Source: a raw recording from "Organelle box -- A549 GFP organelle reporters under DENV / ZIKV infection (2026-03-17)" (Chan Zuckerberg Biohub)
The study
Live A549 human lung adenocarcinoma cells, each well carrying one GFP-tagged marker (NPM1, H2BC21, ACTB, SLC3A2 or G3BP1), were imaged in 3D every 6 h on a spinning-disk confocal in two uninfected wells, a Dengue-infected well and a Zika-infected well. The listed SLC3A2 movies cover uninfected and Dengue conditions.

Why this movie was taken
It is one uninfected control field (well B4), a reference for infected fields with the same marker and fixed contrast. Left: GFP-SLC3A2, a plasma membrane marker, as a maximum projection that may not span the cells' whole depth; gamma 0.7, reduced in size, brightest parts may saturate. Right: label-free phase, one plane, reconstructed from brightfield. Scale 0.353 µm per pixel. Five frames, at 0, 6, 12, 18 and 24 h after the first; filming began a few hours after virus was added to the infected wells. Cells can move, divide or detach unseen between frames. No channel reports infection; bleaching, drift and focus were not corrected. Fields of one well may overlap and are not independent replicates. The field was not chosen for what it shows and may be uneventful.

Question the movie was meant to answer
Without virus, what do cell shape, cell coverage, the SLC3A2 signal and phase appearance look like over 24 h, and does anything change?

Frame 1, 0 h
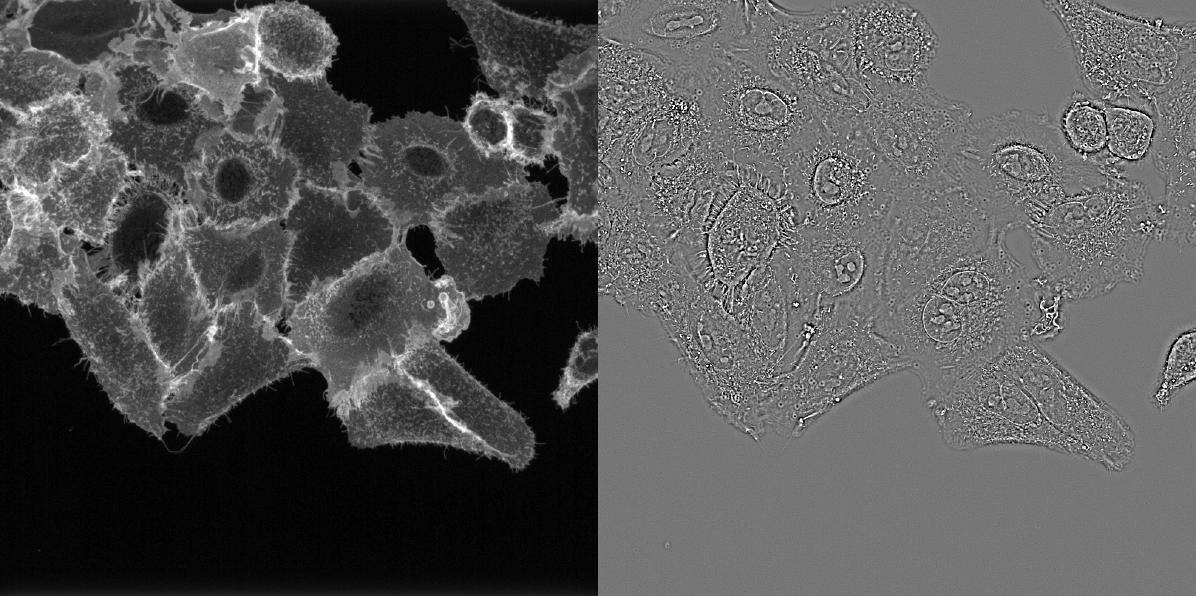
This is an island of A549 lung adenocarcinoma cells, an epithelial line that spreads flat, forms contacts and keeps dividing while space remains. GFP-tagged SLC3A2 (CD98hc) marks the cell surface. In other work this glycoprotein pairs with light chains such as LAT1 to bring them to the membrane for amino acid transport, and it also supports integrin signalling [PMC10562705]. Without virus, this field asks how much shape, coverage and marker signal change through ordinary growth and movement.

The cells look well spread and active. SLC3A2 outlines their borders and picks out fine surface projections, probably microvilli, as well as spikes and retraction fibres at free edges. Contacts shine brightest, at least partly because two membranes abut and steep or folded membrane adds up in projection. Phase shows nuclei with nucleoli. Membrane and microvilli overlie most of them; the few dark nuclear ovals are probably taller cells whose tops the projection missed.

The island is also dividing. One thick interior cell, ringed by radial retraction fibres, shows no nuclear envelope in phase but a scatter of short rods like condensed chromosomes, so it is probably in early mitosis. Two small, rounded cells pressed together are probably daughters of a recent division. One large cell carries a ruffling lamella at its free edge, with marker-lined rings beside it that are probably macropinosomes. It holds two nuclei with no SLC3A2 border between them, so it is probably binucleate. Open substrate below the island leaves room to spread.

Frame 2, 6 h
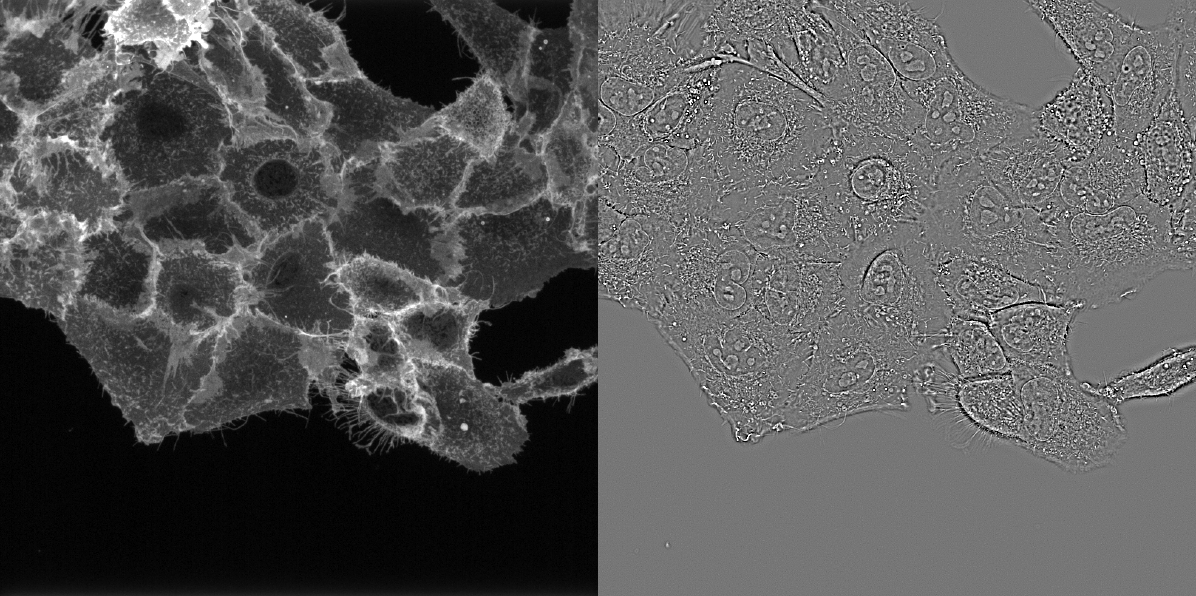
The uninfected island is closing its internal gaps and reshuffling neighbours, as motile, growing epithelial cells would. Cells now join the main island to the group beside it across most of the former cleft. The lone cell at the side has lengthened into a spindle and touches the island's tip. The lower free margin has hardly advanced, so the cells gained coverage, from about 59% to 64% of the field, mainly by filling spaces.

The thick, probably mitotic cell in the interior has been replaced by flat cells with intact nuclei, as expected if it finished dividing, though that was not filmed. The ruffling binucleate cell can no longer be identified. Several smaller, thicker cells with strong SLC3A2 outlines occupy its area, so it may have divided, or moved away while others came in. One of them bears long retraction fibres, a sign that it recently pulled in its edge. Phase resolves no nucleus in it, so mitotic rounding is possible but not shown. The rounded pair is also gone as such, probably because its cells respread, which fits recent division.

Neighbours overlap in broad lamellae, where stacked membranes probably raise the projected SLC3A2 signal. Most interior cells are flat, with intact nuclei and nucleoli, although at least one stays domed over its nucleus. SLC3A2 remains at the surface.

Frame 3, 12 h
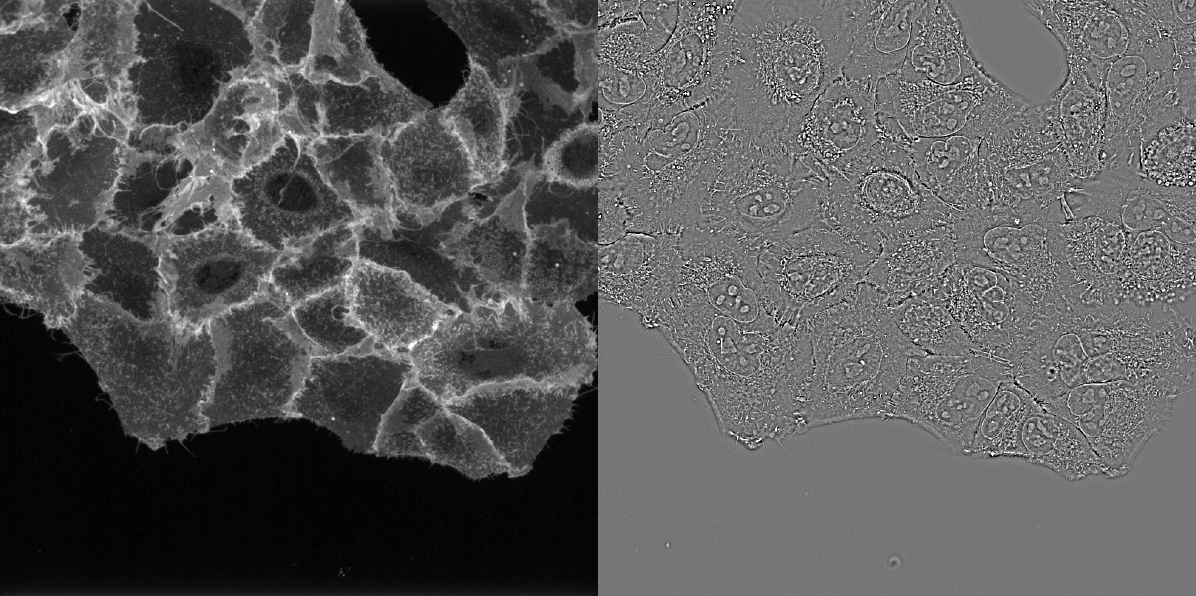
The uninfected island has sealed its large side notch and become a nearly continuous sheet, mostly by spreading and rearranging cells. Broad, flat cells now fill the notch, and the spindle cell that bordered it can no longer be identified. It may have spread into the sheet, or cells from outside the field may have moved in. One of the broad cells contains several nuclei or nuclear lobes with no SLC3A2 border between them, so multinucleate or lobed nuclei occur here without virus. The upper gap has narrowed but is still open, and a small hole crossed by fine fibres lies between cells farther in.

The thick cells with retraction fibres have been replaced by flatter cells with smooth, closely fitted borders. They probably respread once they found neighbours, though individual identities are lost over 6 h. Two small cells sit side by side at the lower margin, with nuclei close together and a short, angled border between them. They are possibly sisters. The longer straight border belongs to one of them and a larger neighbour. The leading margin has again barely advanced over most of its length, so filling gaps still adds more coverage than outward migration.

SLC3A2 stays on borders and microvillus-like projections, and nucleoli are visible in most nuclei, with no sign of widespread rounding or loss.

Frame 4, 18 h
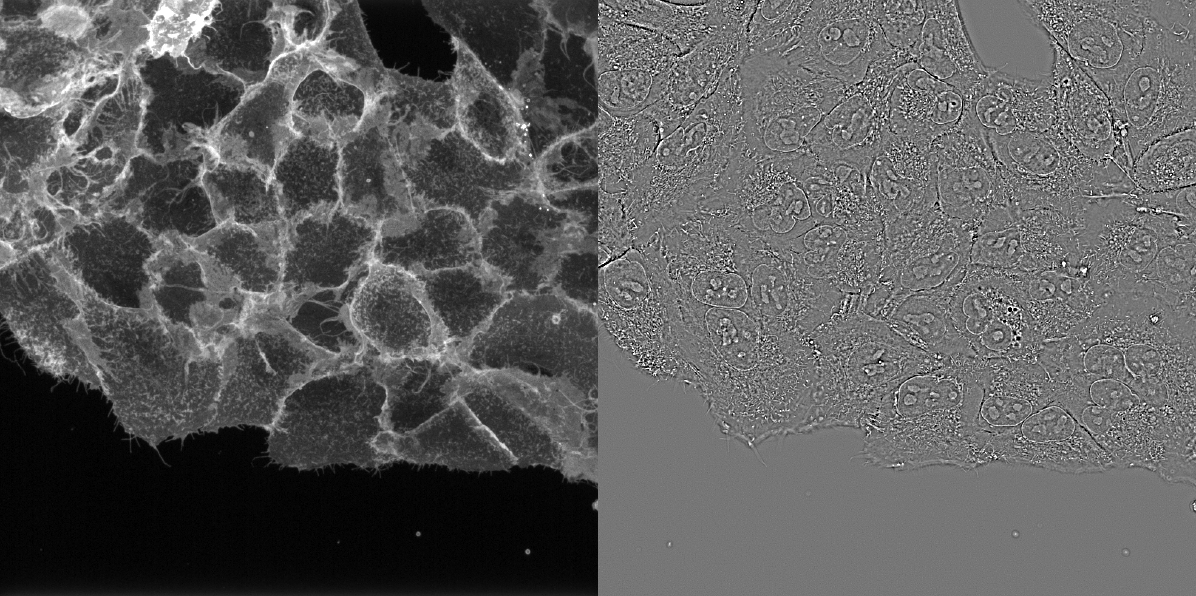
The uninfected sheet is packing more cells into the space while still spreading at its edge. Interior SLC3A2 outlines are smaller and more numerous, probably through division, inward movement or both, though no clear mitotic figure is visible at this time point. The upper gap narrows again, and the small fibre-crossed hole is no longer recognisable. The lower margin, nearly stationary until now, advances by roughly 15 µm where it was concave, as edge cells extend and straighten the front. The two possible sisters, recognised by their adjacent nuclei, stay side by side in almost the same place, and their shared border is now longer and straight.

In the upper-left interior, overlapping lamellae and long fibres show that cells are still rearranging. A very bright, folded patch nearby, like one seen at 6 h, may be a ruffling or raised cell, but phase does not settle which.

Near the centre, a domed, microvillus-rich cell with one lobed and one round nucleus holds a few dark, round inclusions beside them. A cell with a similar nuclear group was in the same place at 12 h without obvious inclusions, so it is probably the same cell.

Most dark nuclear windows seen at 12 h have gone and microvilli cover those areas. Such windows probably meant that the projection missed the tops of taller cells, so their loss could reflect cell flattening or a focus shift. Most nuclei and nucleoli remain intact.

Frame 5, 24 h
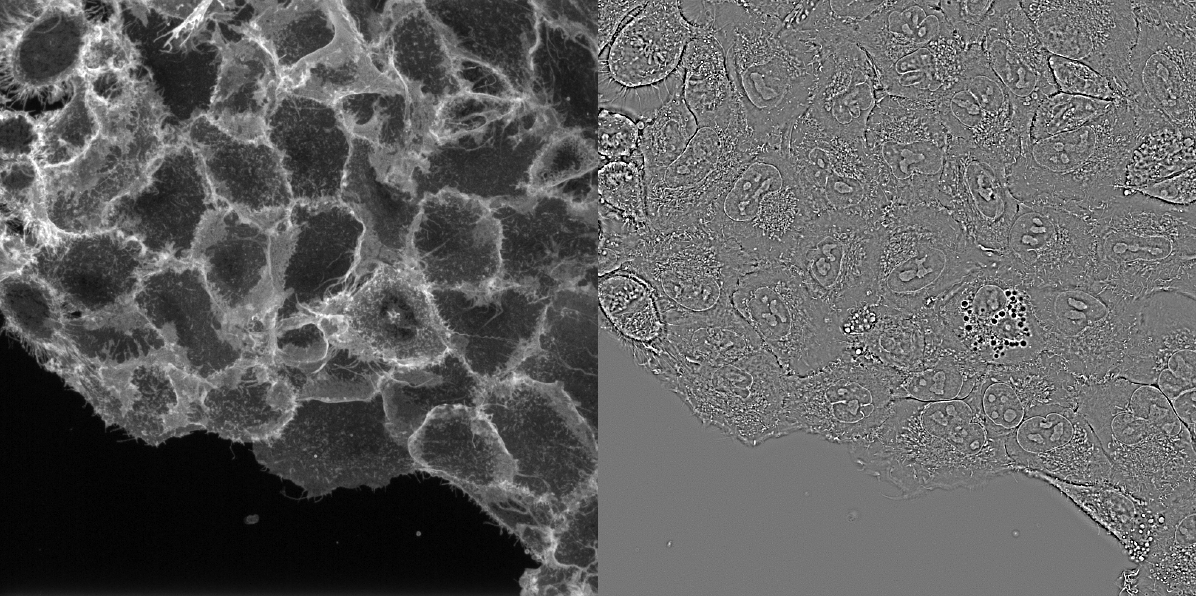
The uninfected sheet has closed its large upper gap and is still dividing, while its margin gains ground unevenly. Cells meet across the former upper opening. The front advances most toward its lower right end, by more than 40 µm, while the upper left margin hardly moves. Spreading, local migration and arrival of cells from outside the field could all contribute. The two possible sisters still lie side by side by their nuclei, but their border has curved into a rounder outline, so contact is kept while the junction is reshaped.

Division is now visible. At the left, a rounded cell shows rod-like chromosomes gathered in a band across its middle in phase, with no nuclear envelope, so it is in mitosis, probably near metaphase. Its retraction fibres span a small new cleft beside it. In other work, cells dismantle focal adhesions to round up and form such fibres at mitotic entry [PMC9106588]. Two thick cells next to it, with condensed-looking chromatin, may be recent daughters. The dark SLC3A2 windows and spiky outlines here therefore reflect mitotic height at least in part.

Near the centre, the domed cell with two nuclei now holds dozens of dark, round inclusions, up to about 2 µm across, where there were few. No SLC3A2 rings match them. Fluid-filled vacuoles fit their low phase better than lipid droplets, which are normally denser than cytoplasm [PMC6027917], but a single plane cannot settle this. One such cell without virus warns against reading inclusions alone as infection.

Surface SLC3A2 and most nuclei remain intact, with no widespread cell loss over 24 h.

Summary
A549 cells form an epithelial sheet by spreading, moving, dividing and making contacts. SLC3A2 marks the surfaces involved: borders, overlapping lamellae, microvillus-like projections and retraction fibres. At 0 h the cells formed an island with open clefts, one ruffling, probably binucleate cell, a thick cell probably in early mitosis and a rounded pair that were probably recent daughters. By 6 h neighbouring groups had joined across most of one cleft, and thicker cells with retraction fibres had appeared near the lower edge. By 12 h the side notch was sealed by broad cells. By 18 h interior outlines were smaller and more numerous, and concave parts of the margin had filled. By 24 h the large upper gap had closed and the front had advanced most at its lower right end. At the left, a rounded cell with a chromosome band was in mitosis beside a small new cleft. Covered area rose from about 59% to 80% of the field, while nuclei visible in phase rose from roughly 27 to 50, so cells also packed more densely. Division, local migration and arrivals from outside probably all contributed. Mitotic cells were seen at single time points, but no division was followed to its daughters and most cells could not be tracked between frames.

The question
The movie answers partly. Uninfected cells changed shape and contacts in every interval, and coverage rose from an island with gaps at 0 h to a nearly continuous sheet at 12 h and a fuller one at 24 h, with its outer margin and a small cleft by a mitotic cell still open. SLC3A2 stayed on borders and surface projections throughout. Its mean signal over covered area changed by only about 10%, with no steady gain or loss, but overlap, cell height and uncorrected focus and bleaching prevent a firm statement about its amount. Phase showed mostly intact interphase nuclei and nucleoli in all frames, with no widespread rounding or loss. The rounded cells seen included mitotic ones, and lobed or multiple nuclei also occurred. One cell filled with inclusions by 24 h. One field cannot establish the normal range.

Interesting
1. A cell with a recognisable nuclear group, probably the same one from 12 to 24 h, went from no obvious dark, round inclusions at 12 h to few at 18 h and dozens at 24 h, without matching SLC3A2 rings. Their low phase favours fluid-filled vacuoles over lipid droplets, though focus could mislead; early stress is one possible cause. The change is clear; its cause is not. Lipid and lysosome dyes with focal stacks and imaging every few minutes would test it.

2. Internal gaps closed while the lower free margin barely moved until 18 h. Cells bordering a gap may be drawn together by neighbours on several sides, or the gaps may simply be narrower. I am fairly sure of the pattern, not the mechanism. A cleft also opened beside a mitotic cell at 24 h, probably because rounding pulled it from its neighbours. Edge tracking across many fields, with actin imaging and myosin inhibition, would help.

3. The probably binucleate cell at 0 h carried a ruffle with SLC3A2-lined rings, suggesting that macropinocytosis internalises this transporter subunit. I am moderately confident that the rings are macropinosomes; a link with binucleation is speculative. Fluorescent dextran uptake, a nuclear label and rapid imaging would test both.

